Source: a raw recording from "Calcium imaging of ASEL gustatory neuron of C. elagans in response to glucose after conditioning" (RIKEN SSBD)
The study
Adult C. elegans expressing the FRET calcium indicator YC2.60 in the taste neuron ASEL were fed overnight on NaCl-free plates with 100 mM glucose (conditioned) or none (naive), then imaged in a microfluidic device while glucose at the nose was stepped. Groups: naive wild type, conditioned wild type, and conditioned unc-13(e51), defective in synaptic transmission.

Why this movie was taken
It is one conditioned wild-type worm among recordings made to compare these groups; it was not chosen for its content. Panels show the same field of the head: CFP (left) and YFP (middle) on one grey scale; right, YFP/CFP ratio, blue (1.4 or less, lower calcium) to red (3.8 or more, higher calcium), brightness following total fluorescence. No label says which part of ASEL is visible. Colour at dim edges or in autofluorescent tissue is not a calcium readout. 241 frames, about 0.546 s apart, about 131 s; 0.4 µm per pixel. Glucose starts at 15 mM, goes to 0 mM at about frame 101 (55 s) and back to 15 mM at about frame 201 (109 s); switch frames are inferred from the protocol. Background-subtracted and smoothed; no motion, bleaching or bleed-through correction.

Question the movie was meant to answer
Does the ASEL YFP/CFP ratio change when glucose is removed or returned in a glucose-conditioned wild-type worm, and if so, when and in which direction?

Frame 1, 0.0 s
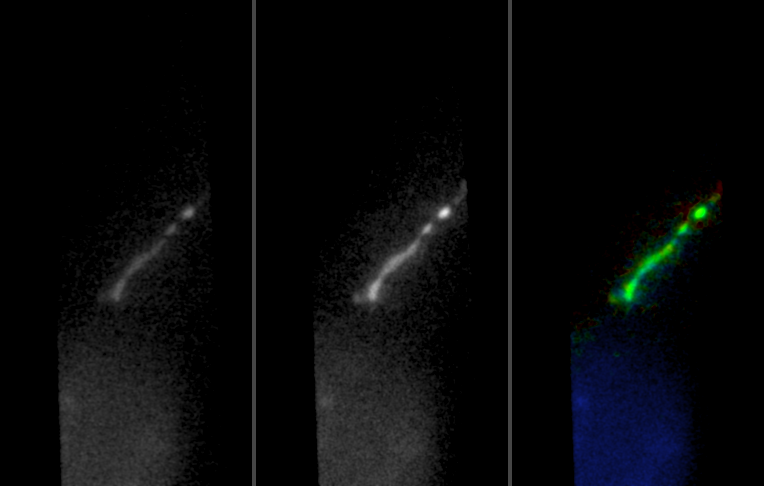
ASEL is the left member of a pair of salt-sensing neurons. Its dendrite runs to the nose, where a cilium meets the outside water, and its axon synapses in the nerve ring. In other work, ASEL depolarises when NaCl rises: receptor guanylyl cyclases raise cGMP, cGMP-gated TAX-2/TAX-4 channels open in the cilium, and the L-type calcium channel EGL-19 carries the signal along the dendrite to the cell body [PMC6401061]. Whether glucose uses this route is not settled here. YC2.60 reports the result: calcium-bound calmodulin folds onto its M13 peptide, bringing CFP and YFP closer, so energy transfer and the YFP/CFP ratio rise.

This worm was fed overnight on glucose without NaCl, and the experiment asks whether ASEL then responds when glucose is removed or returned. A change could arise in ASEL itself or come from other neurons, hence the unc-13 comparison group.

With 15 mM glucose at the nose, ASEL sits at an intermediate ratio, roughly mid-scale, so the sensor has room to report either a rise or a fall. The long slender stretch beside the autofluorescent tissue is most likely the drawn-out cell body and the base of the dendrite, with a short side branch that could be the start of the axon. The two compact swellings beyond it are then beads on the dendrite toward the nose, the brightest one farther out. The stretch is at least as wide as the brightest swelling, about 4-5 against 3.5 µm including blur, so it is slender only for its length. The broad low-ratio haze is probably autofluorescent tissue, not neuronal calcium. One frame cannot show whether this baseline is steady.

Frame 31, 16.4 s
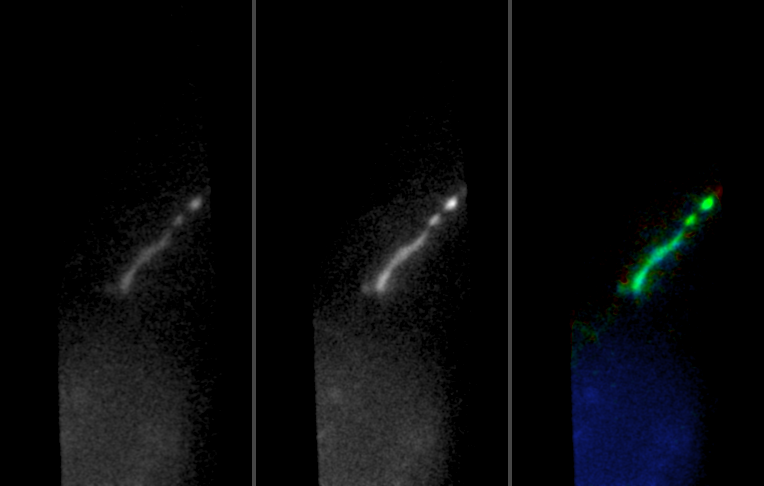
ASEL's calcium baseline is not steady even with glucose held at 15 mM: the YFP/CFP ratio along the process falls from mid-scale after about 3 s, reaches its lowest sampled level near 11 s, and is mostly back by 14 s, ending slightly below where it began. The slender stretch dips further than the brightest swelling, but the whole visible process shifts together. This suggests a cell-wide change rather than a local one.

A plausible cause is a brief drop in calcium entry, perhaps from a small hyperpolarisation closing voltage-gated channels, while pumps keep clearing calcium; renewed entry would then restore the ratio. The drive could be intrinsic to ASEL or synaptic, and this worm alone cannot separate them. Small movements or focus shifts could also contribute, because the process moves slightly and motion is uncorrected.

No glucose switch has occurred, so this is not a response to a glucose step. A later response must stand out from such swings.

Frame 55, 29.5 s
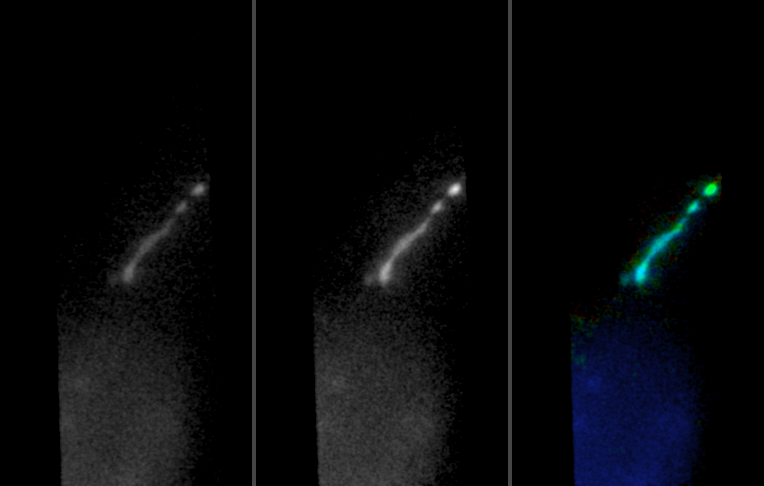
ASEL's calcium appears to dip twice more, briefly, with glucose still at 15 mM. The ratio along the slender stretch holds near its recovered level until about 24.5 s, falls to a low at 26.2 s, is mostly back by 27.3 s, and sinks again at 28.9-29.5 s. Each dip lasts only a second or two and is about as deep as the other. The brightest swelling changes little, as in the dip near 11 s, when the stretch also moved further. At 26 s YFP along the stretch dims while CFP holds, as expected if less calmodulin is calcium-bound and energy transfer falls. In the second dip both channels dim.

Brief dips fit intermittent pauses in calcium entry while pumps keep extruding it. The stretch is not thinner than the swelling, so a higher surface-to-volume ratio does not explain why it dips more. Pumps and channels may be distributed unevenly, or the swelling may buffer calcium more strongly. The worm shifts during the second dip, so focus probably exaggerates that one, whereas the head moves little in the first. Without a glucose switch, this is spontaneous variation or motion, and whether the second dip recovers is not yet visible.

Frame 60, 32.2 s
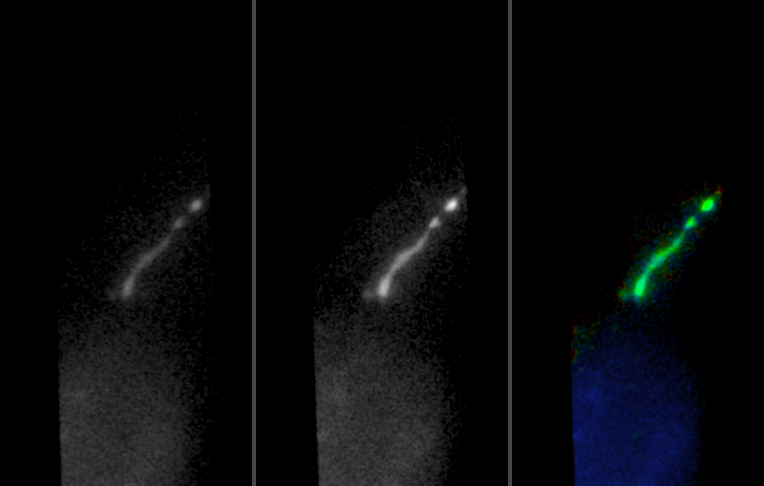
ASEL's calcium recovers from its latest dip, still in constant 15 mM glucose. The YFP/CFP ratio along the slender stretch is still low at 30.0 s, climbs back to mid-scale by about 31.1 s and then roughly holds, with only small patchy variation. The brightest swelling changes much less, so the stretch returns to a similar level. CFP dims slightly along the stretch while YFP is maintained or rises a little, as expected if energy transfer rises as calcium rebinds the sensor.

Most of the rise comes before the larger head shift after 31.1 s, which weakens motion as the main cause of this recovery, though focus drift is not excluded. A rebound within about a second fits resumed calcium entry, probably through voltage-gated channels after a small depolarisation; weaker extrusion against continuing entry could also raise calcium. Whether ASEL or its synaptic inputs drive this remains open. With no glucose switch yet, such dip-and-recovery swings belong to the baseline.

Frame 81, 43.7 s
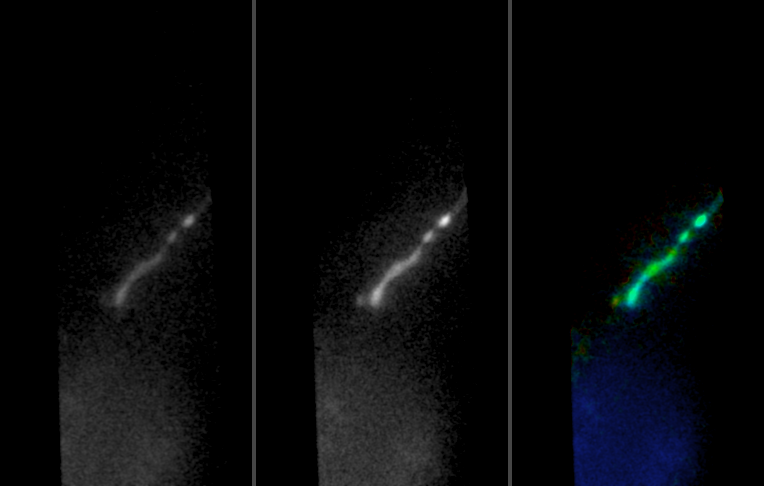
ASEL's calcium sags again with glucose still at 15 mM, this time along the whole visible cell. The YFP/CFP ratio holds near mid-scale to about 38 s, then falls within roughly 2-3 s to a low near 40.4 s. The slender stretch drops most, and the brightest swelling falls clearly too. CFP brightens along the stretch while YFP is maintained, which supports reduced energy transfer. A partial recovery follows: the middle of the stretch is back close to its earlier level at 43.1-43.7 s, its far end less so, and the swelling only in part.

A fall of this kind fits calcium entry easing while extrusion continues, with entry then partly resuming. The head also slides back by about 4 µm as the ratio falls, so focus or alignment between CFP and YFP may contribute, or the same motor activity may accompany a real change in ASEL. The uneven recovery is close to frame-to-frame noise.

The dips are irregularly spaced, which argues against a regular rhythm. ASEL therefore nears glucose removal from a wandering, slightly lowered baseline, so a modest fall after the switch would be hard to attribute to glucose.

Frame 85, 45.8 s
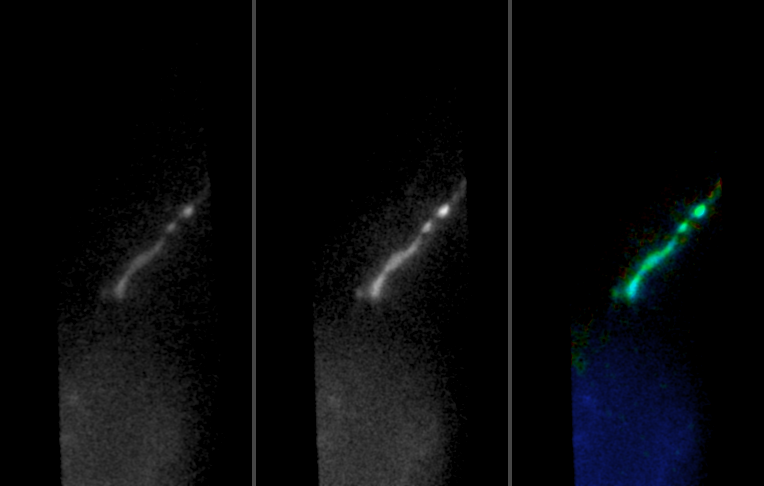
ASEL's calcium stays below mid-scale in constant 15 mM glucose, with no sustained recovery from the last sag. The partial recovery in the middle of the slender stretch at 43.1-43.7 s is gone by 44.2 s. That segment is lowest at 44.8 s and only partly back by 45.8 s, while the far end stays low throughout.

The brightest swelling reads higher at 44.2 s as the middle of the stretch falls, then eases back. Such brief, opposite changes are about the size of the frame-to-frame scatter, so they do not suggest a cell-wide voltage change driving calcium entry; noise or small shifts in focus or CFP-YFP alignment are more likely. Calcium entry and extrusion are probably close to balance here. About 9 s before the expected glucose removal, a convincing response should last several frames, involve the swellings as well as the stretch, and exceed the earlier dips in size.

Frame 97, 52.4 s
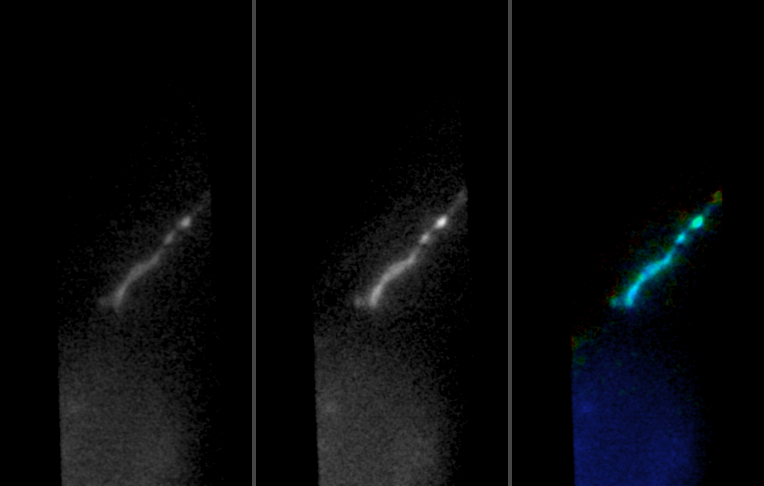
ASEL's calcium sinks a little further while glucose should still be at 15 mM. The YFP/CFP ratio along the slender stretch falls by about 47.5 s, stays low, reaches its lowest sampled level near 51.3 s and is only marginally higher at 52.4 s. The brightest swelling declines within about a second of the stretch, so the lower level now spans the visible cell and lasts several seconds. CFP rises slightly along the stretch while YFP is maintained.

A sustained fall fits calcium entry settling below extrusion, perhaps as ASEL hyperpolarises slightly, until the two balance at a lower level. Because YFP does not fade, YFP bleaching is an unlikely cause. The head drifts back during this period, so focus could contribute.

The descent starts about 7 s before the inferred switch, too early to be attributed to glucose removal. It also shows that duration and involvement of the swellings are not enough to identify a response: it must also break from this downward trend.

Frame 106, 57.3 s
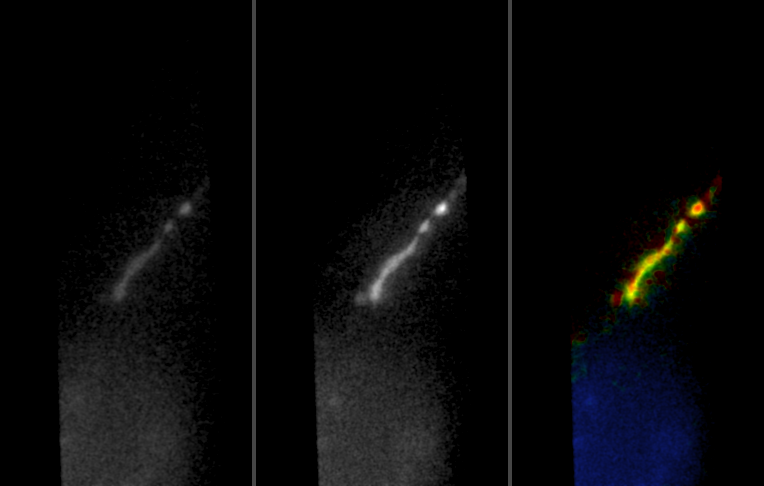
ASEL's calcium rises steeply as glucose is removed, breaking from the downward trend. The YFP/CFP ratio is still at its low level through 54.0 s, shows its first clear increase at 54.6 s and jumps at 55.1 s, with the slender stretch and both swellings rising together within about one frame. It climbs from about 2.0-2.2 to 3.2-3.4 by 57 s, with a time constant near 1.5 s, and the brightest swelling ends highest. CFP dims by roughly a third while YFP brightens modestly, as expected for greater energy transfer. The neighbouring tissue stays at low ratio, and most of the rise precedes the larger head shift, so motion or an illumination change is unlikely to explain it.

Such a cell-wide rise fits depolarisation opening voltage-gated calcium channels, with entry outpacing extrusion. Removal may relieve a glucose-dependent inhibition in ASEL, or other neurons may excite it. A flow disturbance during switching is also possible. The onset coincides with the inferred switch within about a frame, so the delay is too short to measure without a record of the valve and of when the new solution reaches the nose. The rise is several times larger than the earlier swings and is probably a response to removal.

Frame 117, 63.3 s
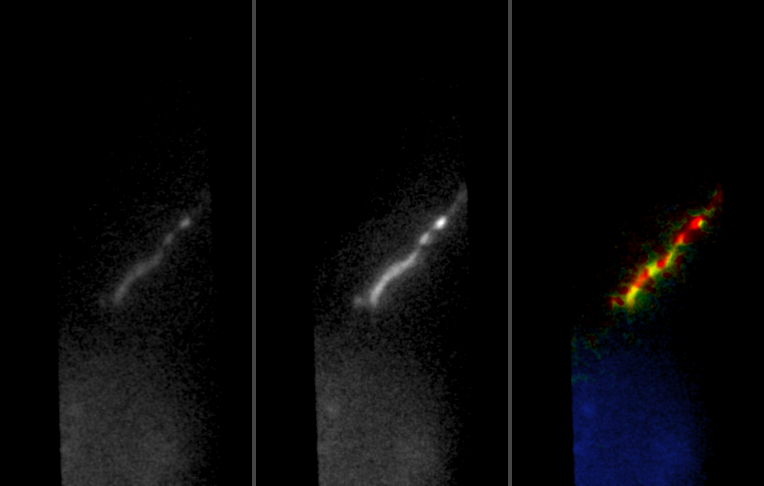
ASEL keeps its calcium high and adds a slower, smaller rise about 2-8 s after the inferred glucose removal. The brightest swelling reaches the top of the ratio scale by 58.4 s, and the slender stretch climbs further until about 59.5-60 s. Both then stay high to 63.3 s with patchy flicker but no sustained fall. CFP remains dim while YFP holds, consistent with continued energy transfer, and the neighbouring tissue stays low.

A plateau means calcium entry still roughly matches extrusion, probably because ASEL remains depolarised, either through its own sensory pathway or through synaptic input. Its persistence makes a brief flow disturbance at the switch less likely as the sole cause. However, YC2.60 binds calcium tightly and releases it slowly, so the sensor may be near saturation and the display is clipped at 3.8; calcium could vary unseen. The hot spots shift between frames, so they are probably noise from weak CFP or slight misalignment rather than local calcium domains.

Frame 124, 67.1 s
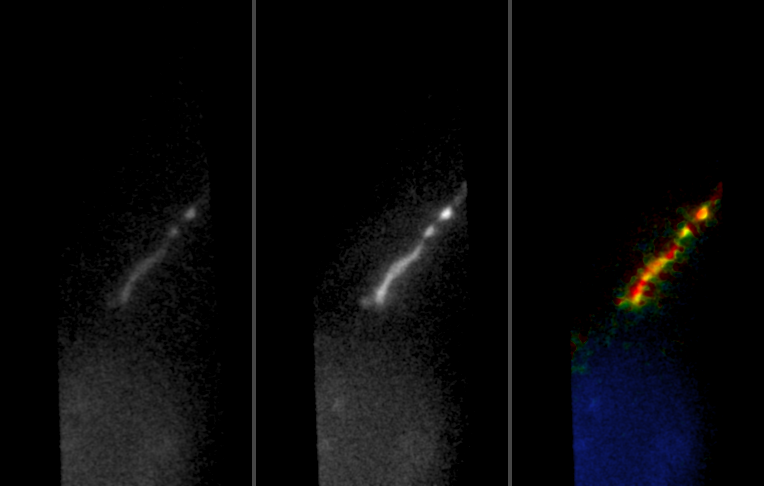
ASEL holds its calcium high about 8-12 s after the inferred glucose removal, with no sustained rise or fall. The YFP/CFP ratio along the slender stretch stays in the upper part of the scale, flickering from frame to frame, and the brightest swelling remains near the top until 66.6 s. At 67.1 s the swelling's ratio drops slightly as its CFP brightens, while the far end of the slender stretch reads higher. One frame of opposite changes during a small head shift is more likely noise or misalignment than the start of recovery.

The plateau therefore still fits calcium entry balancing extrusion, probably under maintained depolarisation, and shows no clear sign yet of channel inactivation or sensory adaptation ending the response. Slow calcium release from YC2.60 could hide an early decline, but is less likely to account for the whole plateau, since the baseline dips recovered and fell within seconds. A real decline should next appear in both swelling and process over several frames.

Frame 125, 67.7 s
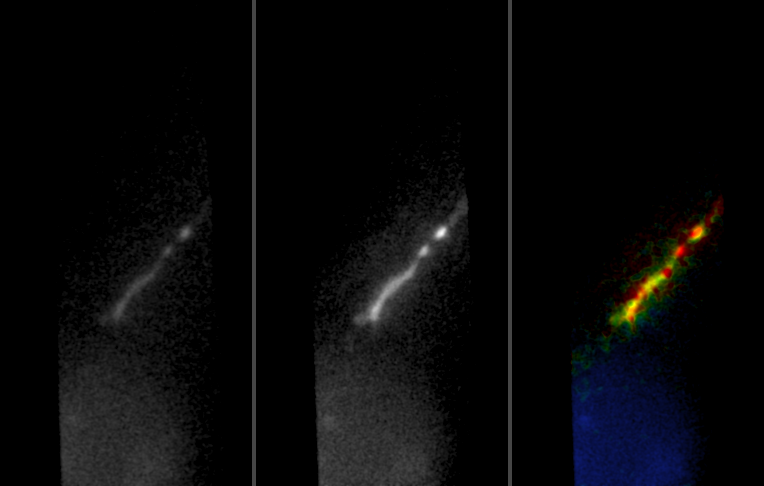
ASEL's calcium stays high about 12-13 s after the inferred glucose removal, with no coordinated change over this half-second. The far end of the slender stretch, which read higher at 67.1 s, falls back, and the middle also reads slightly lower. The small swelling beside the brightest one instead rises toward the top of the scale, while the brightest swelling stays high, little changed. A fall in voltage-driven calcium entry should lower neighbouring segments together, so this mixed pattern is not convincing recovery.

The head shifts again, and higher ratios line one flank of the process, as expected if CFP and YFP are slightly misaligned, so the segment differences are probably not calcium gradients. The far end's reversal supports reading its earlier rise as flicker. Calcium entry probably still nearly balances extrusion, but a slight decline in the slender stretch cannot be excluded from one frame.

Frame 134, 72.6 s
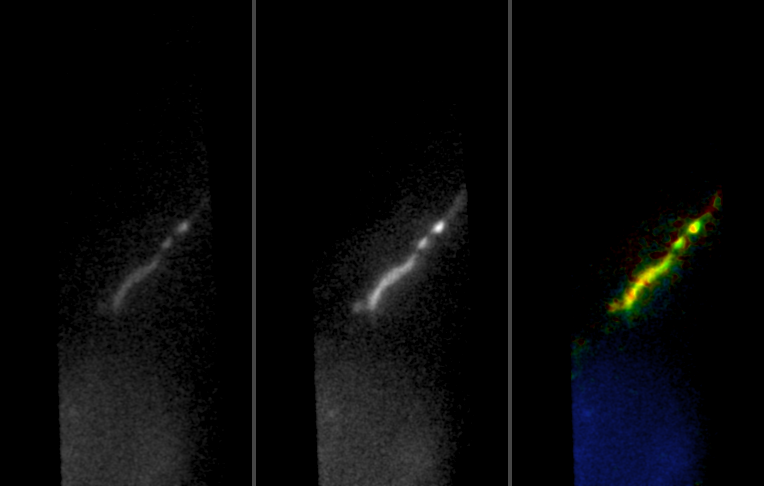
ASEL's calcium eases down from its peak about 14-18 s after the inferred glucose removal, while glucose should still be absent. The YFP/CFP ratio stays high with flicker to about 70 s, then declines in every visible segment: the brightest swelling goes from about 3.6 to 3.2, and the slender stretch, including its far end, from about 3.4 to 3.2. CFP brightens slightly as the ratio falls while YFP barely changes. All segments still read far above the level before removal, so this is a partial decline.

Extrusion probably now exceeds calcium entry slightly, as sensory adaptation, channel inactivation or fading synaptic drive would each allow. Slow calcium release from YC2.60 could mean that calcium began falling earlier. The swellings drop somewhat more than the stretch, the reverse of the baseline dips, but they had also risen higher. The head slid back abruptly at 67.7-68.2 s and stays farther back than before, so focus or misalignment may contribute, and later frames must show whether the decline lasts.

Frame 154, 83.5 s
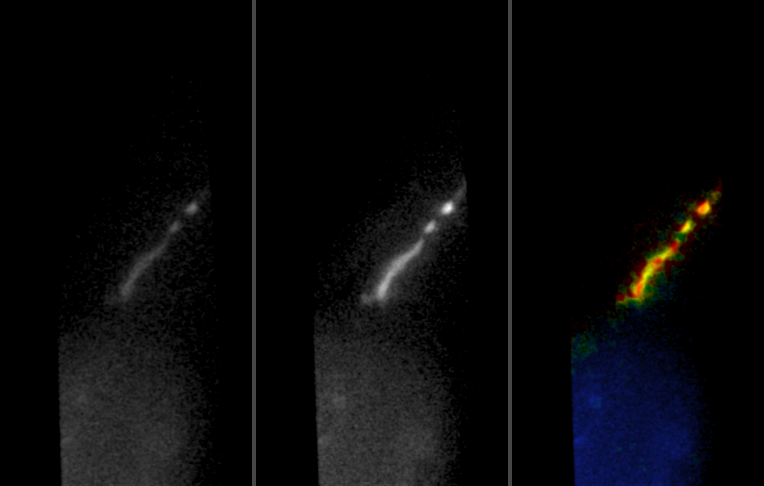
ASEL's calcium settles at a level somewhat below its first peak and fluctuates there, up to about 29 s after the inferred glucose removal. The decline from the peak persists: the brightest swelling reads near the top of the ratio scale again only in isolated frames, as at 74.2 s, and averages about 3.4 compared with 3.75 at its peak. The slender stretch likewise averages about 3.2 compared with 3.5. The stretch sags slightly at about 78-80 s, then rises from 83.0 s to the upper range by 83.5 s.

The response has therefore partly adapted, and calcium entry still nearly matches extrusion at an elevated level. Sensory adaptation, partial inactivation of calcium channels or weakening synaptic drive could each produce such a step down to a plateau. The sag comes while the head is drawn back, and the rise as the head slides forward by about 10 µm. Focus or CFP-YFP misalignment may therefore create part of these swings, or ASEL's calcium may truly vary with the motor state. Whether sensory or synaptic drive sustains the elevation remains open.

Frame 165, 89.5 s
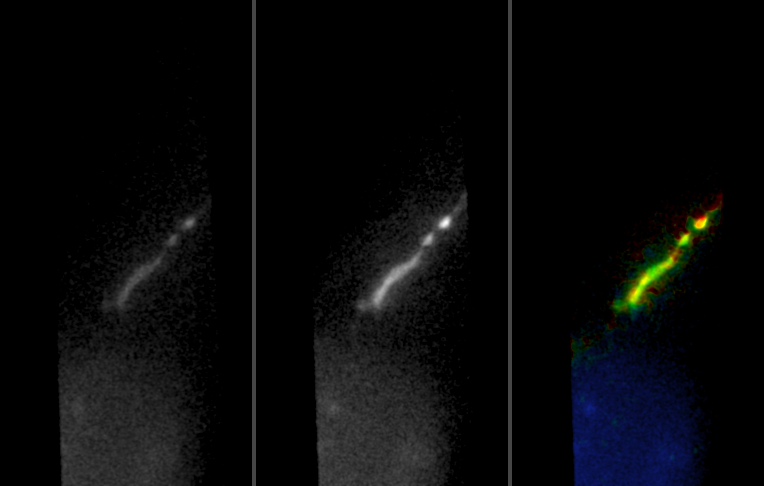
ASEL keeps its calcium elevated until about 34 s after the inferred glucose removal, then its slender stretch falls within the last second. From 83.5 to 88.5 s the YFP/CFP ratio along that stretch stays in the upper scale with patchy flicker, so the high level reached at 83.5 s was not a single-frame event. At 89.0-89.5 s the stretch reads clearly lower, and the small swelling tends lower too, while the brightest swelling remains high.

The fall resembles the sag at 78-80 s and the baseline dips. Calcium entry may have paused briefly while extrusion continued, with the brightest swelling lagging. The head has been drifting back since about 86 s, as it also was drawn back during the earlier sag, so a change in focus or CFP-YFP alignment could also contribute. Two frames cannot distinguish a transient dip from further adaptation. Glucose is still absent, so its return cannot be the cause.

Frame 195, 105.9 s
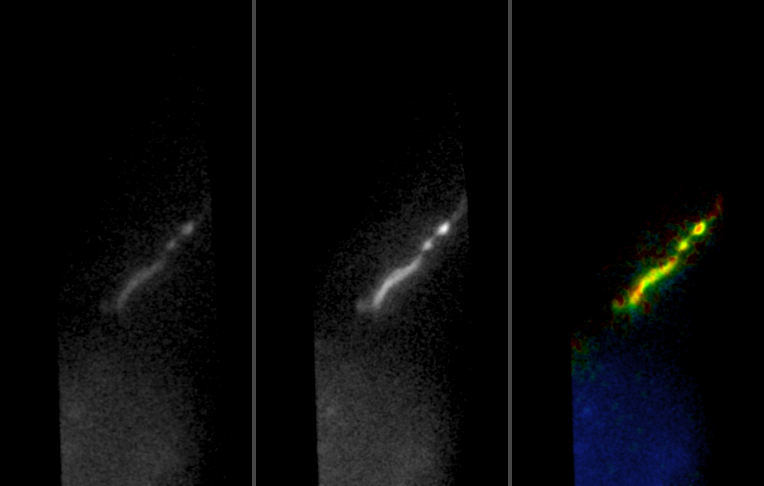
ASEL keeps its calcium above the pre-removal level for about 51 s after the inferred glucose removal, because the drop that began at 89 s proves temporary. The fall goes on to a low near 91-92 s and is cell-wide: the slender stretch, the small swelling and, to a lesser degree, the brightest swelling all take part. The YFP/CFP ratio then recovers gradually by about 97-98 s and holds with patchy flicker to 105.9 s, near 3.2 along the stretch. That is below the first peak of about 3.5, but keeps most of the rise. Edges of differing ratio around the swelling are probably misalignment.

Calcium entry probably eased for several seconds and then resumed, a swing like those of the baseline but around a higher level. The low coincides with the head being drawn back, and recovery follows as it moves forward again, so motion may account for part of it. Sustained elevation suggests that ASEL stays depolarised while glucose is absent, by sensory or synaptic drive, after partial adaptation. Slow release from YC2.60 smooths the signal, but cannot explain a renewed rise.

With return expected at about 109 s, a convincing response would be a fall across swellings and stretch that is deeper and lasts longer than this dip.

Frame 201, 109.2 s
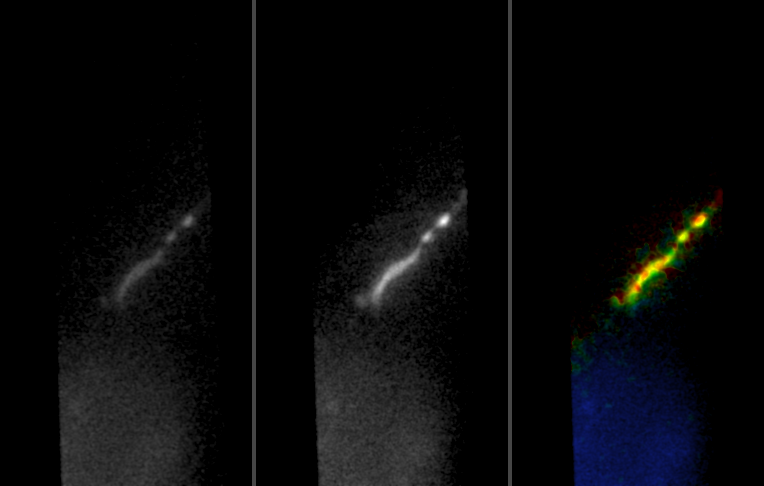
ASEL still holds its calcium high at the inferred moment of glucose return, about 54 s after removal. The slender stretch dips slightly at 106.4 s, then its YFP/CFP ratio reads somewhat higher from 107.5 to 109.2 s. The brightest swelling stays in the upper scale and regains a high-ratio centre, so its lower centre at 105.9 s was flicker rather than early recovery. The small swelling beside it drops only at 108.6 s and is back by 109.2 s, too brief and isolated to be a cell-wide fall.

Calcium entry therefore probably still matches extrusion, with no sign that further adaptation is ending the elevation. The small upward drift begins before the inferred switch and is within earlier swings, so it should not be credited to glucose. ASEL meets the return step from a plateau slightly below its first peak, so the sensor still has some room to report a further rise and ample room to report a fall.

